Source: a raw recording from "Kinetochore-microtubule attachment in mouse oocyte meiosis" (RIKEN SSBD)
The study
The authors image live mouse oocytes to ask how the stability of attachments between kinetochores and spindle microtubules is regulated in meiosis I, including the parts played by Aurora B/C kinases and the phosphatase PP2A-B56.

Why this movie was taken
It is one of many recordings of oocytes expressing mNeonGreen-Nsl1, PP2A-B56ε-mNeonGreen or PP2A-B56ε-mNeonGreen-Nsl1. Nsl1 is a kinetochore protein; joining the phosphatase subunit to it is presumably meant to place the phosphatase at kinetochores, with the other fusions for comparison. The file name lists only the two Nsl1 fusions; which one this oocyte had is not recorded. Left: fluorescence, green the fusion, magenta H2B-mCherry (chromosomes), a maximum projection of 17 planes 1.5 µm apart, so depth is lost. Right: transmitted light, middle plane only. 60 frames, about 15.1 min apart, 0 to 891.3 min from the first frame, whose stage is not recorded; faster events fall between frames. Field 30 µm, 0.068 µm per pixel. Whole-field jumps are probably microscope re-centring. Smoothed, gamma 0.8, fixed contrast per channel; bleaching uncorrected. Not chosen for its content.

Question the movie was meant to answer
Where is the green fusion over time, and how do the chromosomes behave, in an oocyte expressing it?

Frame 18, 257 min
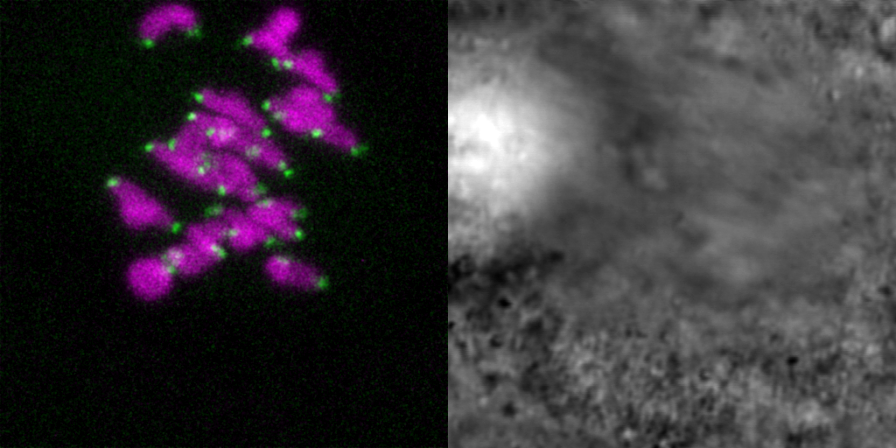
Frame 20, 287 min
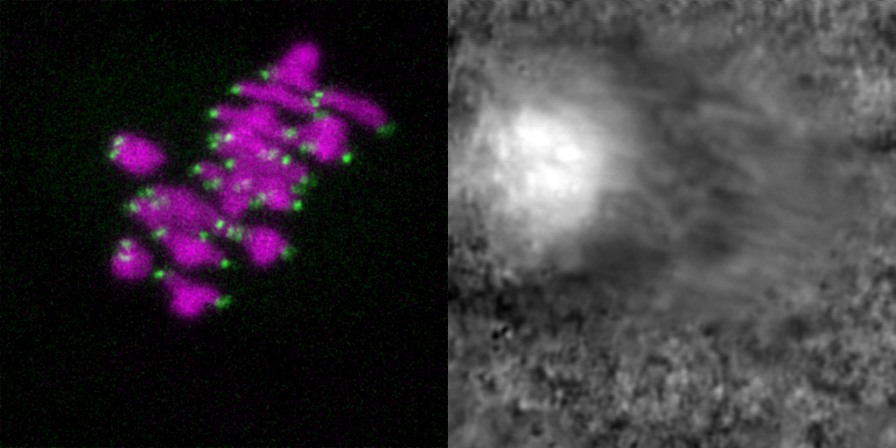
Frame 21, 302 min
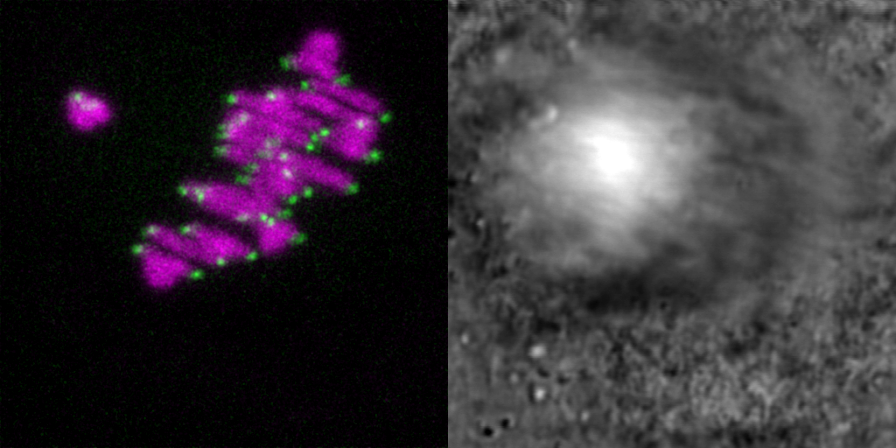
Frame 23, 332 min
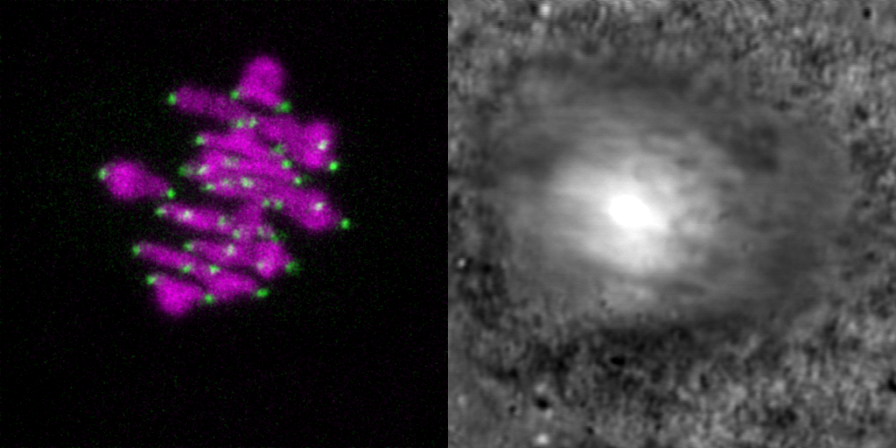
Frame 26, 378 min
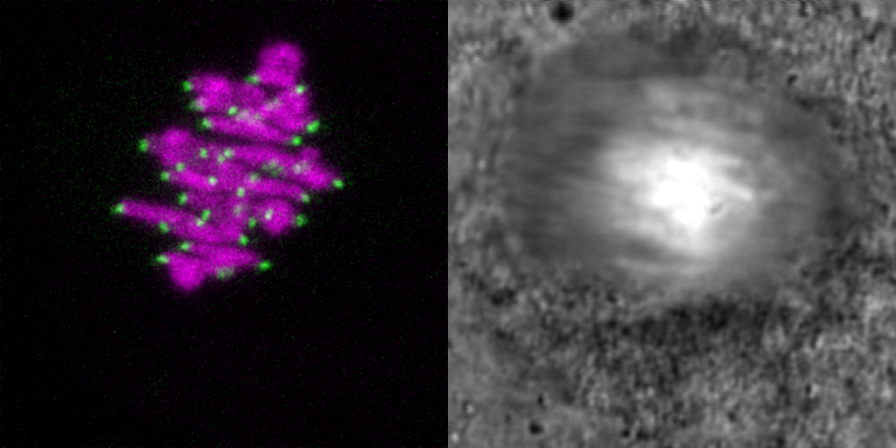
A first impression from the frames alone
One bivalent goes far off the plate with both kinetochores poleward, then is re-stretched and recovered within about 30 min. Seen: a rounded body with close foci at the band edge (287 min) is probably the one isolated nearly 7 µm away at 302 min. It is a teardrop with separated foci at 317 min, almost touches the band at 332 min and merges by 347 min. Inference: a same-pole (syntelic) attachment was converted to a bipolar one late, after most bivalents were already aligned. The outward trip and the start of the return each fit within one 15-min interval, and the bivalent elongates before it reaches the plate. That suggests the inner kinetochore captured fibres from the opposite pole while still far off the plate, rather than being carried back first. This bears directly on the attachment-stability question, because correction still works with this fusion on kinetochores.

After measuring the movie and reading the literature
Stray chromosome pair turns and rejoins the line-up
In one mouse egg cell, one paired chromosome with both attachment points facing one end of the spindle apparently moved further that way, then stretched towards both ends and rejoined the others within about 45 minutes, which looks like ordinary correction of a wrong attachment.

In mouse oocytes, homologous chromosomes are joined as bivalents that must end with one homologue's kinetochores facing each pole. The tests that would prove the cause could not be run: no z-stacks, no labelled microtubules, 15-min frames, no inhibitor and no recorded genotype. What follows is geometry from 1 bivalent in 1 oocyte.

The sequence the first reader saw is there. At 287 min two foci lie 0.93 um apart, both at the outward end of a rounded body just off the band. At 302 min an isolated body on the same axial track is 6.7 um away, its foci within 1.3 um but spread around its middle. At 317 min it is a teardrop 3.2 um off with foci 3.9 um apart; at 332 min they are 4.7 um apart; by 347 min it has merged. The step from 287 to 302 min is inferred: the track fits within about 1 um, but H2B share overlaps that of other bodies.

The likeliest reading is a mono-oriented bivalent that became bi-oriented. The maximum projection could make a depth-tilted, already stretched bivalent look unstretched at 302 min; it could not make the separated foci at 317 and 332 min. Earlier isolated bodies have spacings of 0.5-3.0 um, so spacing alone is not decisive. Nor is the order known: 3.5 um of inward movement preceded the first view of separated foci.

Two inferences fail. The event is not late: breakdown of the nucleus is at 45-60 min and alignment starts at 242-272 min, so this is about 4 h in, when congression normally finishes. And nothing can be said about correction with 'this fusion', which is unrecorded.

It is not a rule either. Of two close-foci bodies at 287 min, one made the excursion and the other was no longer isolated next frame. At 272 min a body with foci 3.2 um apart was 4.3 um off on the opposite side; whether it is the same bivalent crossing over cannot be decided. No further excursion of this size is detected to 891 min. The full sequence is in 0 of 3 other movies; milder returns appear in 2 of 3, with foci unreadable.

The phenomenon is known. The source abstract describes incorrect attachments that form and are later stabilized correctly or not. PMC3816256, the nearest paper opened, says same-pole attachment of homologues must be undone by Aurora B/C. PMC5957430 says mouse meiosis I has multiple re-orientation cycles, and PMC6680117 shows syntelic chromosomes returning from poles in meiosis II. The source paper and Kitajima 2011 could not be read. What is left is a clear single example of expected behaviour.

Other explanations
1. Order variant inside the best reading: lateral carriage inward first, opposite-pole capture second, within 302-317 min. About 30 %; 15-min sampling cannot order them.
2. Already bi-oriented but tilted in depth at 302 min: about 12 %. For: round body, foci over its middle. Against: both foci at the outward end at 287 min; neighbours run in-plane.
3. Different bodies at 287 and 302 min: about 12 %, raised because H2B share overlaps other bodies (272 min right-hand body 6.2-6.3 %, edge body 6.5 %, range 3.8-7.2 %). Against: same axial track within about 1 um, whereas the other close-foci body would need a lateral jump of about 7.5 um.
4. Artefact of drift, re-centring, bleaching or repeated frames: under 2 %; measured against the other chromosomes, whose lateral ends are stable, and consecutive frames differ. The rest, about 4 %, is unlisted.
Separate prehistory, compatible with the best reading: pole-to-pole traverse. The right-hand body at 272 min may be the left-hand one at 287 min (18.8 um axial, about 1.25 um/min), about 15 %. For: similar lateral offset (1.9 vs 0.7 um). Against: a right-edge or in-plate bivalent may be its descendant.

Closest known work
Nearest opened: PMC3816256, mouse oocyte meiosis I. Says attachments of maternal and paternal kinetochores to the same pole must be disrupted by Aurora B/C, citing Kitajima 2011, and describes a highly dynamic phase ending in bi-orientation. Same class of event and stage. Left over: only the distances and timing of one bivalent, not a new behaviour.
Kitajima, Ohsugi and Ellenberg 2011 Cell (not opened; seen only as cited): tracked all kinetochores in mouse meiosis I and probably contains such tracks.
PMC5957430 (opened, passages): says mouse oocyte meiosis I involves multiple cycles of chromosome re-orientation; own data are fly spermatocytes.
PMC6680117 (opened, passages): mouse meiosis II; syntelic chromosomes lie near poles with small inter-centromere distance, move poleward, return and bi-orient. Its table gives about 4 h congression in mouse meiosis I. Differs in division and in sisters rather than homologues.
PMC7363986 (opened, passages): cites incorrect attachments mostly corrected during meiosis I.
PMC12457643 (opened, passages): spindle elongation stretches bivalents at the equator; no polar excursion in the passages read.
PMC4507009 (opened, passages): separated univalents oscillate between poles; here the homologues stay joined.

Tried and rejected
- H2B area for identity: not discriminating (5.4-8.1 um2). H2B share: supportive but weak once compared with 22 single-sized bodies, 3.8-7.2 %; axial track used as the main evidence.
- Focus spacing of earlier isolated bodies as an 'unstretched' reference: 0.5-3.0 um, n=7, partly merged bodies, so 1.3 um at 302 min does not by itself prove an unstretched bivalent.
- Off-plate detector with 1.5 um exclusion: finds frames 18, 19, 21 and 22 and none from 23 to 60 in the main movie. It misses near-plate bodies by design.
- Descendant of the 272 min right-hand body, by eye: ambiguous.
- Threshold failure in frame 22 at 40 and above: traced to the mask clipping the inner focus.

